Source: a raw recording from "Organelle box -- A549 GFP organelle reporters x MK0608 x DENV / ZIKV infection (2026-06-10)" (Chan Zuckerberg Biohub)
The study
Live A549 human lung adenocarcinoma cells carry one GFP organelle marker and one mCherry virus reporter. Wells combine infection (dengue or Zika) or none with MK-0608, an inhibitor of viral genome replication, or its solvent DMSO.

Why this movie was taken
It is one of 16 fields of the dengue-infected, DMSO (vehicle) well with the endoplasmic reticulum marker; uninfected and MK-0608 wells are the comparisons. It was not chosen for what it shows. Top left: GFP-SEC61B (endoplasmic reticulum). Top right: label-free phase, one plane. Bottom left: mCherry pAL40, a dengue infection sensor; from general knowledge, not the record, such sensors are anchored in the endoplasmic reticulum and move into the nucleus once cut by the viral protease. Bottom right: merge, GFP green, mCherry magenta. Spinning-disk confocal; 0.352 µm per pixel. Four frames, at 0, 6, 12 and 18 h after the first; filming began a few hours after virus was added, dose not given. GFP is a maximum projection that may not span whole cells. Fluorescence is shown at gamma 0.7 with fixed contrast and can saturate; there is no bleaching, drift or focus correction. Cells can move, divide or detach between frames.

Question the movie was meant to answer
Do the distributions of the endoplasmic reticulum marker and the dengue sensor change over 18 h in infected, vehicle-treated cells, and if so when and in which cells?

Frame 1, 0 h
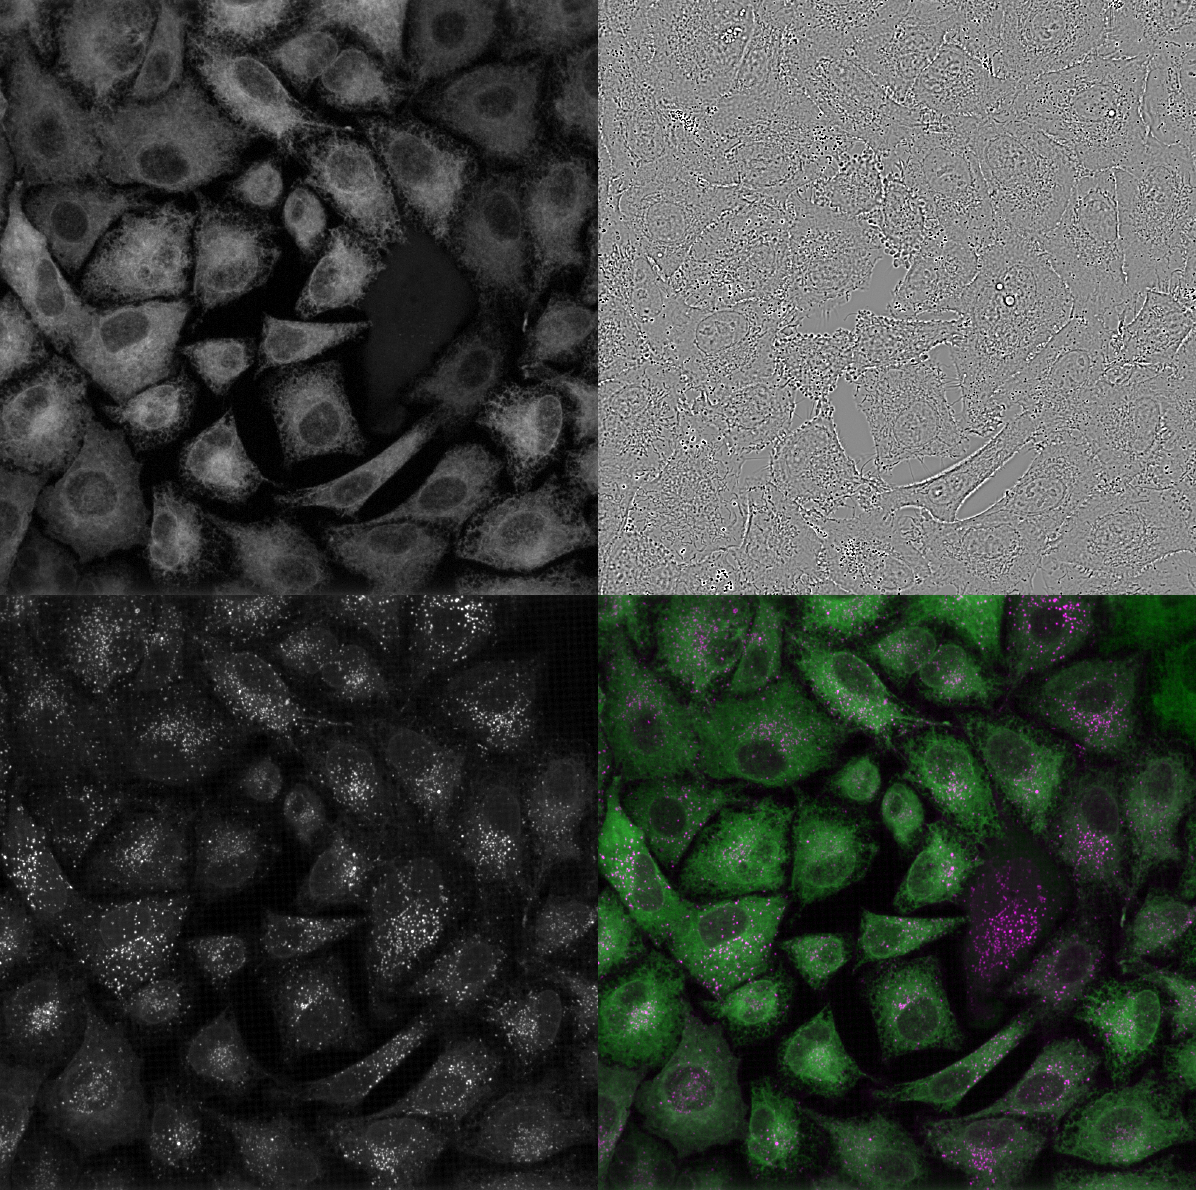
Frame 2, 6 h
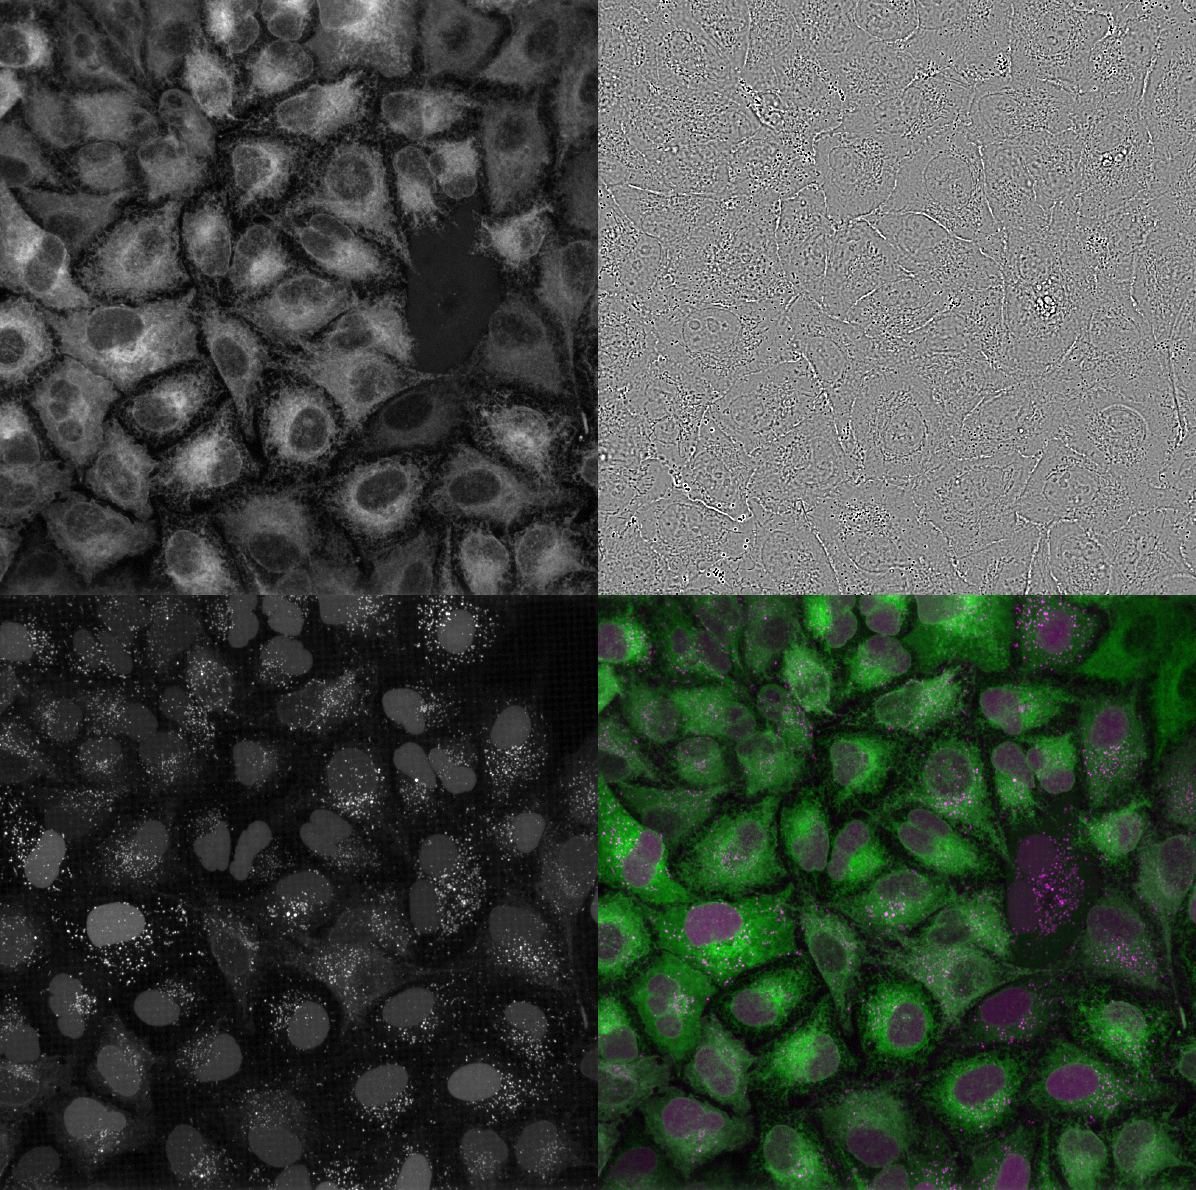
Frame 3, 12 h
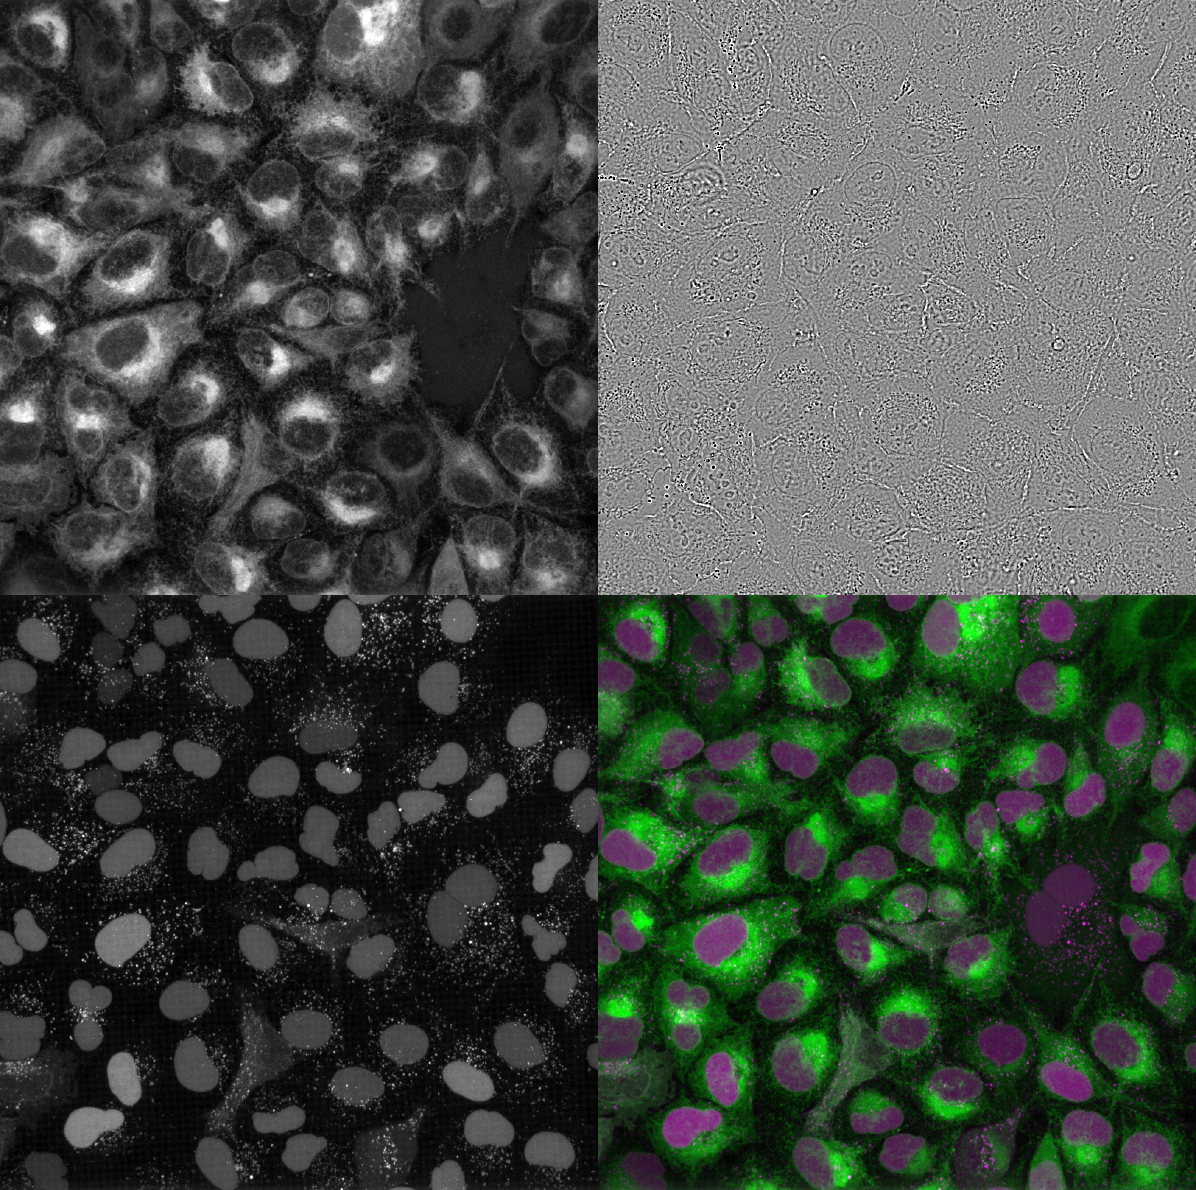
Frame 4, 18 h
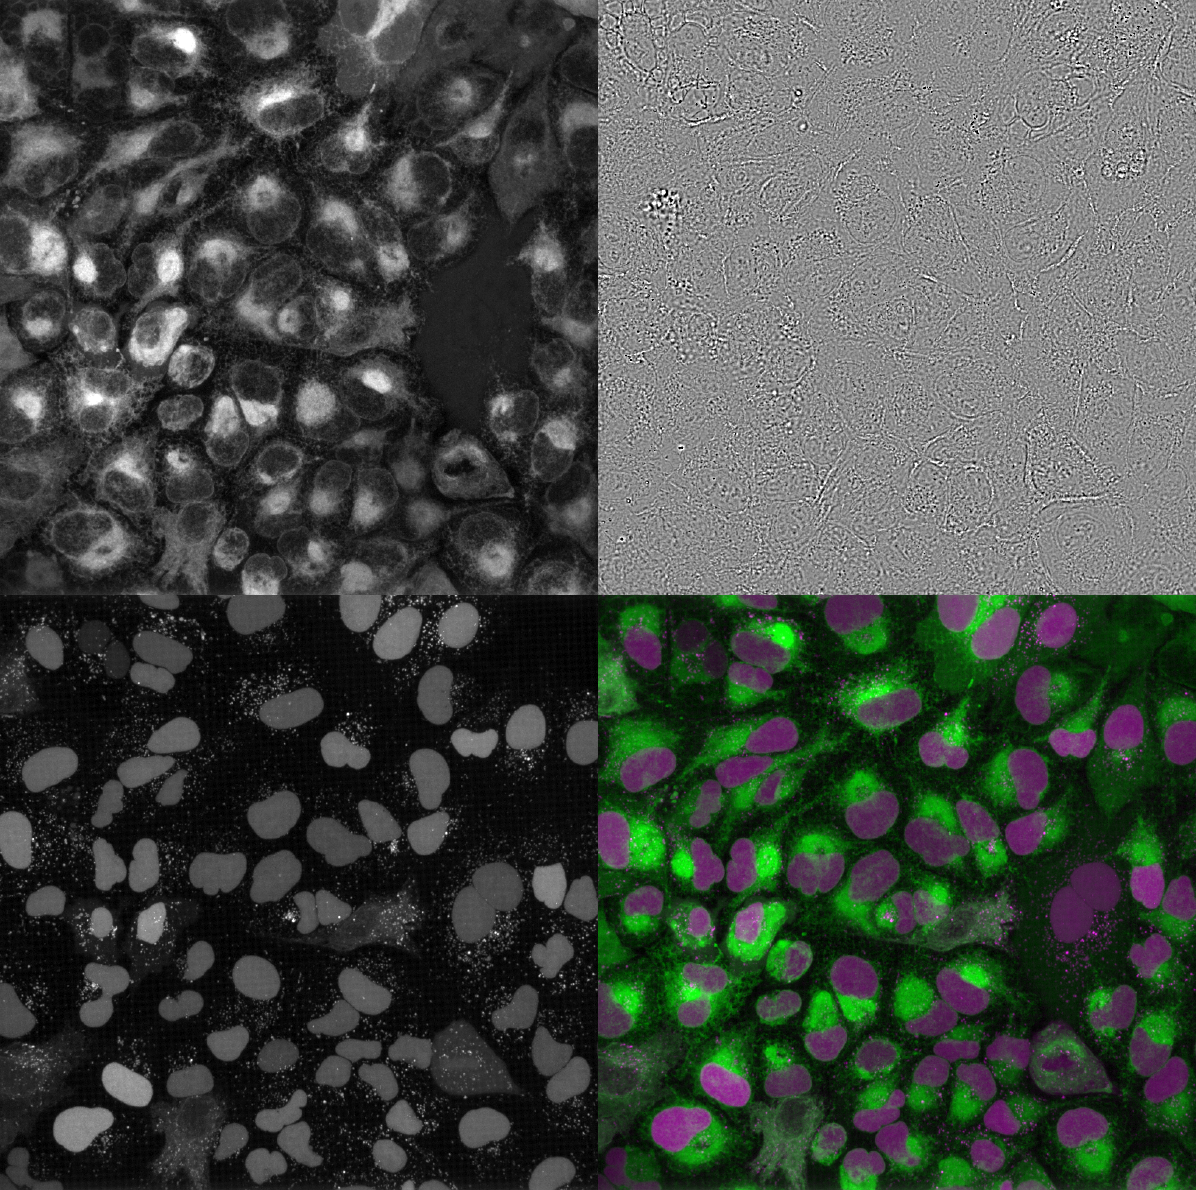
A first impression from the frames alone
Two-step response: protease reporter fills nuclei before SEC61B ER gathers into a one-sided mass. Frames: many nuclei hold mCherry by 6 h while SEC61B is still mostly a spread network; dense one-sided masses are widespread only at 12 h and tighter at 18 h. Some filled-nucleus cells still have even ER at 12 h. Earlier notes report that MK-0608 fields fill late and form few masses. Inference: cleavage needs little viral protein, whereas the mass may need replication-amplified protein or membrane. The mass could therefore be a second, replication-dependent readout of the same cell.

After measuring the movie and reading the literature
Dengue sensor often fills nuclei before ER gathers
At 6 hours of filming, 41 of 64 dengue-infected lung cells whose nuclei already held the viral-protease sensor did not yet have a strongly gathered endoplasmic reticulum, and most such cells that could be followed gathered more of it in the next 6 hours.

The test the claim most needs, following unfilled cells at fine time steps, cannot be run: frames are 6 h apart, and my tracks start from cells already filled. What can be said is narrower.

The sensor begins in cytoplasmic puncta and network. By 6 h, 51-58% of scored nuclei are filled in the three vehicle dengue fields, and 80-93% by 12 h. Dense perinuclear SEC61B grows mainly between 6 and 12 h; in the main field its area goes 3.4, 5.1, 8.8, 10.0%, while uninfected fields stay at 1.5-4.4%. At 6 h, 41 of 64 filled cells were below the uninfected 95th percentile for ER gathering. Of 42 filled cells followed to 12 h, 39 gathered more, and 12 crossed the cut-off, the direct fill-then-mass cases; none of these were in C1_8 (0/10).

Evidence against a clean two-step response: 23 of 64 filled cells were already gathered at 6 h, 16 of 42 tracked cells were above at both times so their order is unknown, and cells did not tighten from 12 to 18 h. At 6 h, 17 of 56 dense blobs did not touch a called filled nucleus; in the crops I saw no compact mass in a clearly unfilled cell, but I was not blinded. A graded response crossing a visible threshold later fits best.

The cause is untested. MK-0608 fields fill later (37/46 and 32/45 by 18 h). At nuclear signal 0.14-0.30, 11/42 MK cells at 18 h were gathered, against 75/99 vehicle cells at 12 h, and tracked MK cells gained less (+0.32 versus +1.10). Against this, 15/22 MK cells still rose, asymmetry change did not differ, the brightest nuclei were similar (5/12 versus 8/18), and tracked C1_8 cells ended no higher than MK cells. The sensor is nearly used up by 12 h in vehicle cells, so equal nuclear signal need not mean equal viral protein. There is one well per condition, and no uninfected MK field was opened.

The GFP image is a maximum projection that may not span the cell; thicker cells could mimic gathering. Flat uninfected fields argue against this as the whole cause, not in every cell.

The components are known. The nearest paper opened, PMC9640912, shows protease-dependent nuclear entry and perinuclear ER rising together in single dengue-infected cells; PMC10754076 shows ER gathered into perinuclear compartments. The dataset has no paper. Left as possibly new is the sensor-positive, gathering-poor state under a polymerase inhibitor.

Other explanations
1. True second step triggered by RNA replication (about 10%). For: MK differences above. Against: graded start at 6 h; related NS proteins form compartments without RNA replication (PMC6714791).
2. Delay only: MK cells are earlier in the same course (about 15%). For: MK at 18 h resembles DMSO at 6 h (p = 0.67); filling time known only to 6 h. Against: smaller gain over equal follow-up, but not versus C1_8.
3. Detector cut-offs create the order. Partly true: a third of filled cells at 6 h already pass the ER cut, and pale nuclei are missed.
4. Projection: a maximum projection of a thicker or rounder cell could look like gathered ER, and may not span the cell. Not excluded per cell. Against as the whole cause: uninfected fields crowd too but stay flat.
5. Crowding, Golgi-side asymmetry or dying cells at 18 h: some contribution; same uninfected argument.
6. Direct MK-0608 effect on ER: not tested; no uninfected MK field was opened.

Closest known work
PMC9640912 (opened, passages read): nearest. FlavER in U2OS: ER-anchored NLS sensor plus ER marker in the same living dengue-infected cell, every 20 min. Nuclear entry from ~8 hpi, half-maximum ~14 hpi; perinuclear ER intensity rises and correlates with nuclear sensor (Figs 7-8 by caption). Differs: no lag and no polymerase inhibitor in the passages read; ER intensity, not a one-sided mass.
PMC10754076 (opened, passages read): ER concentrated in perinuclear main replication compartments, live, mainly Zika in HeLa, dengue in its supplement; rises with viral RNA from 16 hpi. Similar mass by appearance. Differs: no protease sensor and no polymerase inhibitor in the passages read.
PMC3366941 (opened): early dengue ER rearrangement needs viral protein synthesis; fixed cells.
PMC6714791 (opened): tick-borne encephalitis NS proteins form compartments without RNA replication.
PMC11271582 (opened): JNJ-A07 blocks dengue vesicle packets; other drug and readout.
PMC6508626 (abstract only): NS1 interaction needed for RNA replication, not for replication organelle formation.
PMC4862633 (abstract only): 7DMA inhibits Zika replication; no ER result.
Left as new: only the possible sensor-positive, gathering-poor state under a polymerase inhibitor.

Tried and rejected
The first segmentations called bright perinuclear sensor 'nuclei'; a texture and edge rule fixed this, checked on uninfected fields. Nuclear brightness as viral dose was rejected: inconsistent correlation and sensor depletion. Mass-first search: no convincing case, but 17/56 blobs at 6 h were not beside a called filled nucleus. Tracks cover a minority of cells (nearest neighbour plus area, ambiguity cut) and start from filled ones. Not run: uninfected MK-0608 fields, tracks from unfilled cells, blinded scoring. Cannot be run here: finer time sampling, NS3 or dsRNA stain.

